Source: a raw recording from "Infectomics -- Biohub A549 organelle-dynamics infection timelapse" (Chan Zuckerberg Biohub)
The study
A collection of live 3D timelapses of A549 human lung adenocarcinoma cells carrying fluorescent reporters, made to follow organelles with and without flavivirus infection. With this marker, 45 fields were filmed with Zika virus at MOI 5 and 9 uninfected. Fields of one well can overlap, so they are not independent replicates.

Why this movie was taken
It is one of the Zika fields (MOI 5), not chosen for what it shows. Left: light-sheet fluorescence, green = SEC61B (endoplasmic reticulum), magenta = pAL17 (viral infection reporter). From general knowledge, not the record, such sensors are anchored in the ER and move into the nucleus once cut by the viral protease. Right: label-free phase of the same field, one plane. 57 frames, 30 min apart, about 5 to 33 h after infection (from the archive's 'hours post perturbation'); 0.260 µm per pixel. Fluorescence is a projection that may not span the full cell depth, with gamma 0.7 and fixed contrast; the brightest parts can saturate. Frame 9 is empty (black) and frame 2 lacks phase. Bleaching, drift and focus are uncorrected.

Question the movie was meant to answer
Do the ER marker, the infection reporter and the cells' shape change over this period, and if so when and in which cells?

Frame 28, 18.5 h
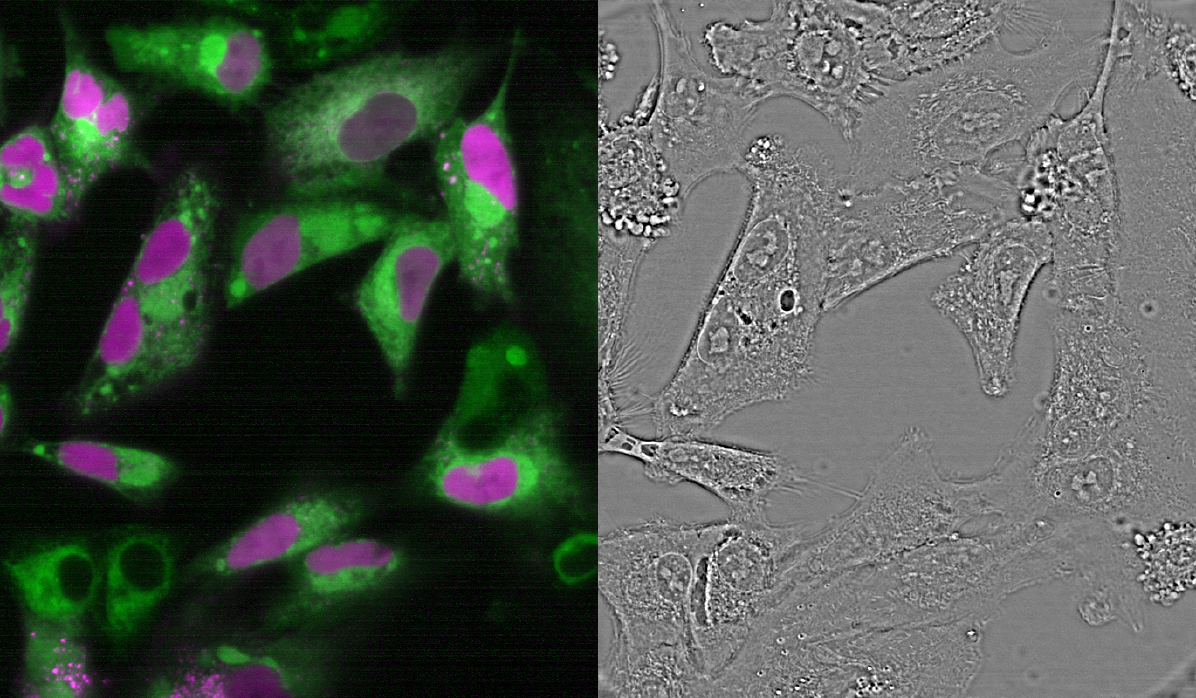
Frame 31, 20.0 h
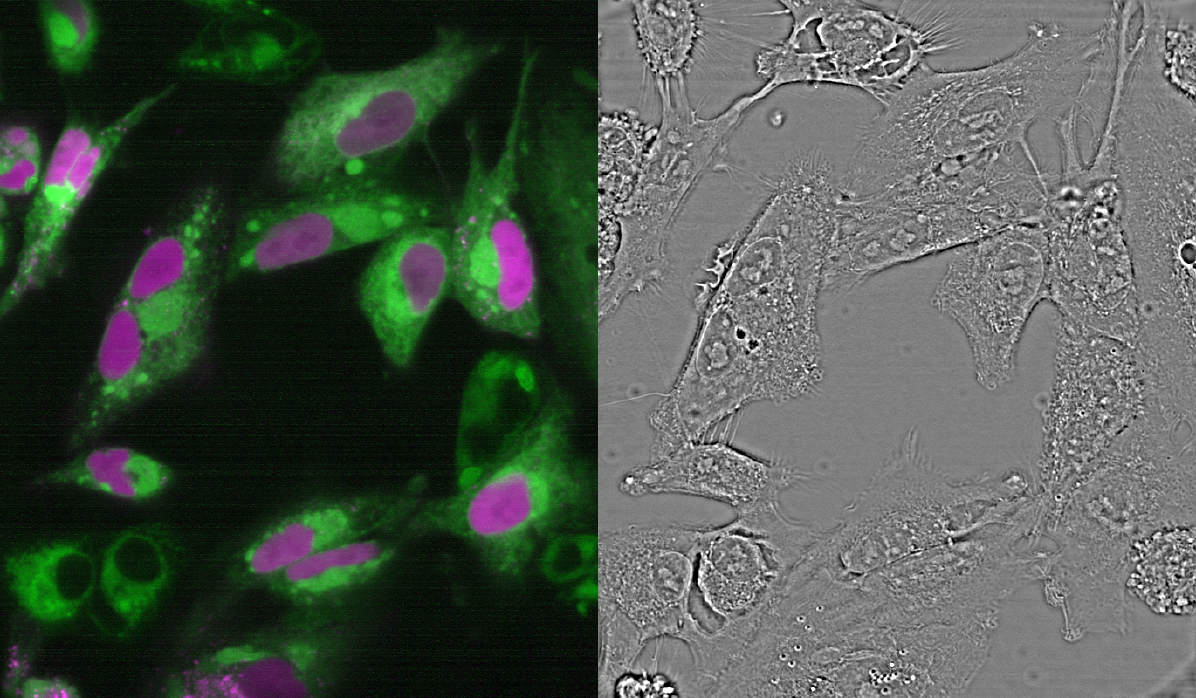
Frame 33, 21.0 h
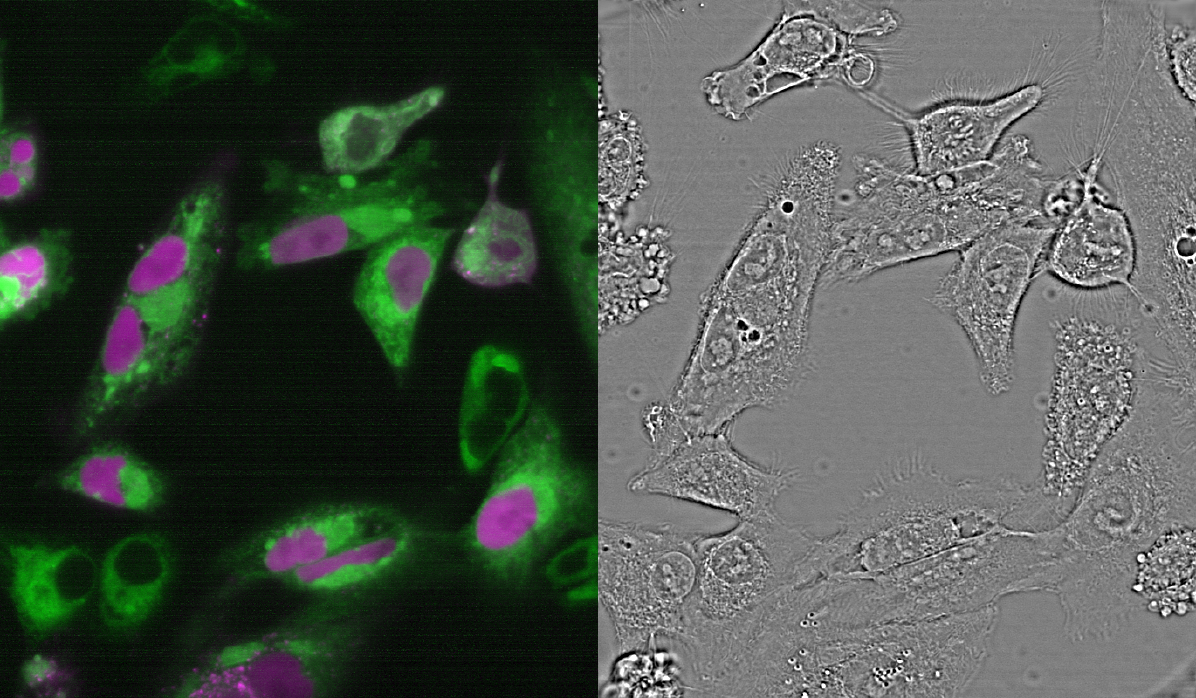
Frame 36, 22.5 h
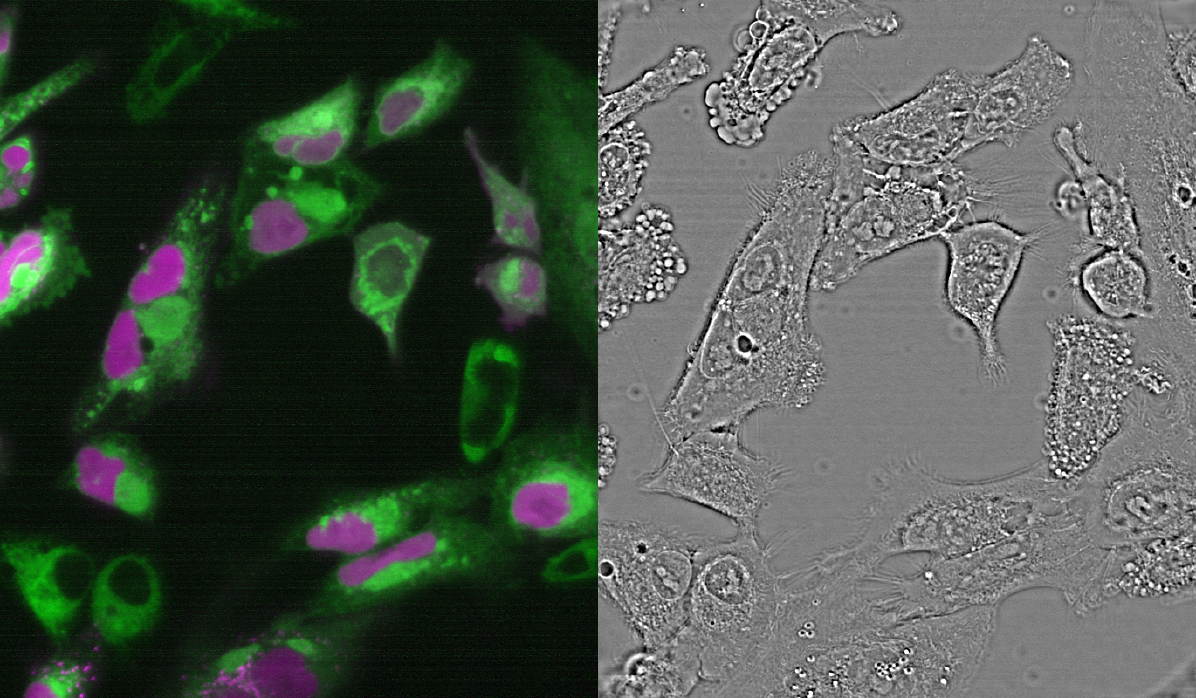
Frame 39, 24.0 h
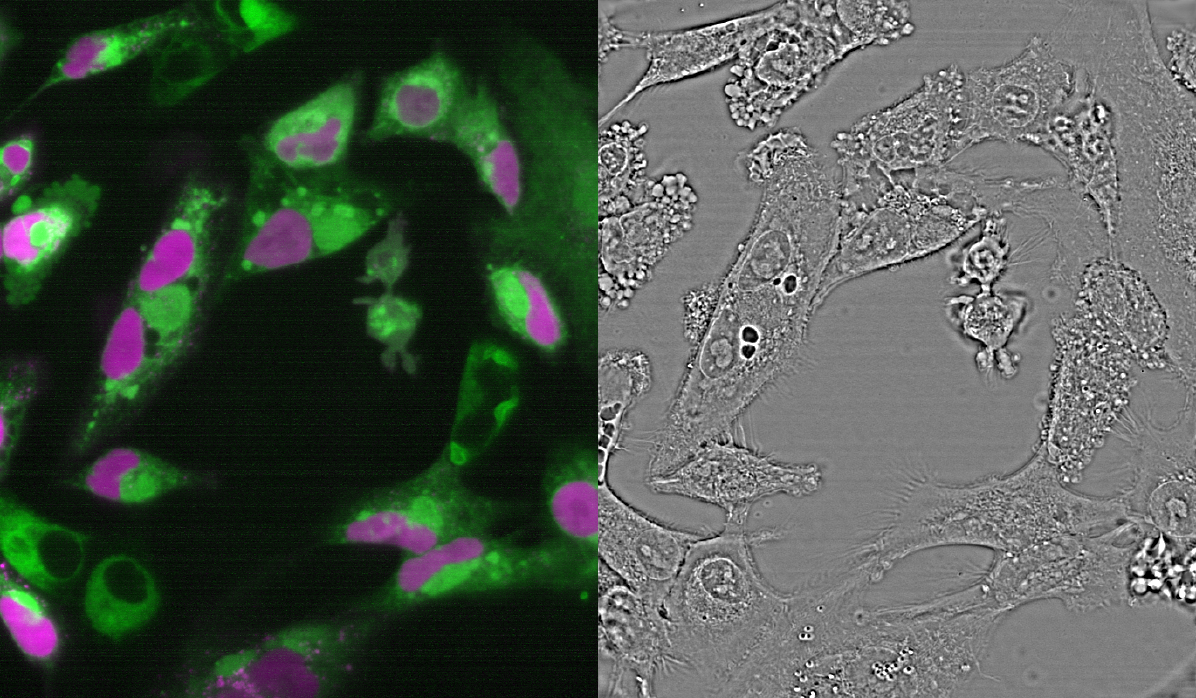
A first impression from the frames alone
Late compact ER masses are rich in SEC61B but nearly free of pAL17. At 5-8 h the ER-rich cytoplasm of the two-nucleus cell carries both markers. The mass that condenses later shows strong SEC61B and almost no pAL17, while both nuclei are strongly enriched in pAL17. In the bright upper-left cell the dense mass at 11-11.5 h carries both markers, and by about 19-20 h SEC61B dominates. If pAL17 is an ER-anchored sensor, gathering ER should also gather uncut sensor. Its absence would mean that this membrane was stripped by cleavage before or during compaction, or that the mass excludes the sensor. The pAL17/SEC61B ratio inside the mass could be a more local readout of protease action than nuclear enrichment. Saturation limits the reading in the brightest cell.

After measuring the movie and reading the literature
Late ER masses keep some infection sensor
In four fields of Zika-infected cells, the bright clumps of endoplasmic reticulum that form late look empty of the infection sensor, but 33 of 34 measured clumps held more sensor than the cytoplasm around them; the cytoplasm as a whole had lost most of its sensor, and only some clumps were poorer still for their amount of ER marker.

A Zika-infected cell gathers its endoplasmic reticulum (ER) into a compact mass beside the nucleus. Here the masses are bright in SEC61B and seem to lack the sensor pAL17. The first reader asked whether that membrane had been stripped or excludes the sensor. No stain, uncleavable sensor or 3D stack was available, so cause is untested.

The sensor is not absent. Cells expressing only SEC61B read 1-2% of green in red; the two-nucleus mass reads 26% at frame 28 and about 15% at frame 57. Across four Zika wells, 33 of 34 measured masses (20 of 20 at frame 36, 13 of 14 at frame 50) are redder than their surroundings and none falls below 5%. Some of that red could be projected from above or below the mass. The mass looks pure green because weak magenta is lost in the merge.

Most loss is cytoplasm-wide. In the two-nucleus cell R/G was about 0.85 at 5-8 h and 0.40 by frame 24, before the mass rounded up. It fell from 0.64-0.77 to 0.14-0.24 in four of four Zika fields, against 0.48 to 0.40 and 0.71 to 0.46 in two uninfected fields of one well. Nuclei brighten meanwhile. That this is cleavage is inferred.

A local deficit is real in some cells and missing in others. At frame 50 the mass had under 0.8 of its ring's ratio in 4 of 4 (B4), 3 of 4 (A4), 1 of 4 (B2) and 0 of 2 (A3); in controls 0 of 2. At frame 36 it was 5 of 20, with another 5 above 1.2. B4 masses were poorer even than equally dense ER (0.49-0.68, three masses), which speaks against a pure density effect. The two-nucleus mass matched dense peripheral ER at frames 31-42, then fell below it; the neighbour had no late deficit. Extending the surrounding pixels to mass density predicts late sensor within 4-19%, always slightly too high in infected wells. Local cleavage, partial exclusion and SEC61B packing all remain possible. The upper-left cell saturates.

The nearest paper opened, PMC9640912, filmed a dengue sensor leaving the ER for the nucleus while the ER marker stayed and perinuclear ER brightened. PMC10754076 describes Zika main replication compartments of concentrated ER at these times, and PMC12336820 shows subdomain-dependent dengue cleavage. What is left as new is only the residual ratio inside the masses and its unevenness. The record has no paper.

The reader's low ratio stands; 'nearly free' does not, and a local protease readout is not shown.

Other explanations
1. Extra local cleavage in the mass (about 15%). For: late deficits in A4 and B4 absent from controls, including against dense ER in B4. Against: no late deficit in the neighbour cell, 0 of 2 in A3 and 1 of 4 in B2; two-nucleus mass equals dense peripheral ER at f31-42. Untested: no protease stain.
2. Partial exclusion of sensor, or preferential packing or retention of SEC61B, in the mass (about 15%, may coexist). Fits the same numbers; needs a cleavage-resistant sensor. Complete exclusion is contradicted by 33 of 34 masses.
3. Diffuse cut sensor or nuclear haze raising R in sparse cytoplasm. Partly supported: intercept 26-27% of ring R late in A3 and B4, only 7-9% in B2 and A4; haze is small beside the two-nucleus cell but was not measured elsewhere. It would not explain the B4 deficit against dense ER.
4. Crosstalk or saturation: crosstalk (1-2% of G) would hide, not create, a deficit; saturated masses were left out, and the upper-left cell is unreadable.
5. Bleaching or ordinary reporter loss: contributes (uninfected fields lost about 17-35%) but not enough for the 69-80% loss in infected fields.
6. Display: in the green-magenta merge R/G of 0.15-0.25 looks pure green (inference).
7. Projection: see tried_and_rejected.

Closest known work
Nearest: PMC9640912 (opened): ER-anchored protease sensor with NLS plus luminal ER marker, live DENV-infected U2OS cells. Same: reporter moves to the nucleus from about 8 h, ER marker stays, perinuclear ER intensity rises with nuclear signal; its Figure 7 caption describes image series with magenta reporter and green ER. Different: DENV, KDEL marker; reporter/ER ratio measured in the nucleus, not in ER masses.

PMC10754076 (opened): ZIKV in HeLa concentrates ER into perinuclear main replication compartments (>80% of infected cells at 32 h, about 51% of cellular ER in them) with NS proteins and dsRNA, rising from 16 h. Same: the masses, timing and place. Different: other ER marker, no protease sensor.

PMC12336820 (opened): DENV protease cleaves a sheet-targeted (SIGMAR1) reporter, but not efficiently a tubule-targeted (RTN4A) one. Same: cleavage depends on ER subdomain. Different: scored by nuclear signal; no ratio in condensed ER in the passages read.

PMC7708840 (not opened, abstract): ZIKV dense central ER tubular matrices. PMC7600424 (not opened): analogous enterovirus reporter.

Left as new: only the measured residual sensor/SEC61B ratio inside the masses, and its uneven local deficit between wells.

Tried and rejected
First two-nucleus measurement kept bright pAL17 puncta in the periphery, inflating its ratio (0.30-0.40); repeated with puncta removed. Automatic blobs mix true masses with ordinary dense ER and a few dying cells, miss some masses (including the two-nucleus one at frames 36 and 50), and use rough nuclear masks in controls; few control blobs qualify (6). Some dense-ER comparisons were undefined or nonsense (for example 4.34 and -24.37, small or background-level patches) and were not used. At frame 36, 5 of 20 infected masses had ratios ABOVE 1.2 (opposite to a deficit). Early controls also show low ratios in places (0.70 in A2 fov8, frames 1-8) and B4 had 0.64 in frames 1-8 from very few blobs, so a low ratio alone is not infection-specific.

Could the projection have produced it? Partly. Out-of-plane nuclear or cytoplasmic pAL17 projected onto a mass would add R and could account for some of the apparent residual, and a thicker cell under the mass raises both channels; so R mass > R ring does not prove sensor in the mass membrane. Within-cell ratios cancel thickness only if both channels project alike. The cytoplasm-wide fall is less exposed, since uninfected fields are projected identically. Field ratios change with which cells are in view. Searches cover open PMC titles and abstracts only.

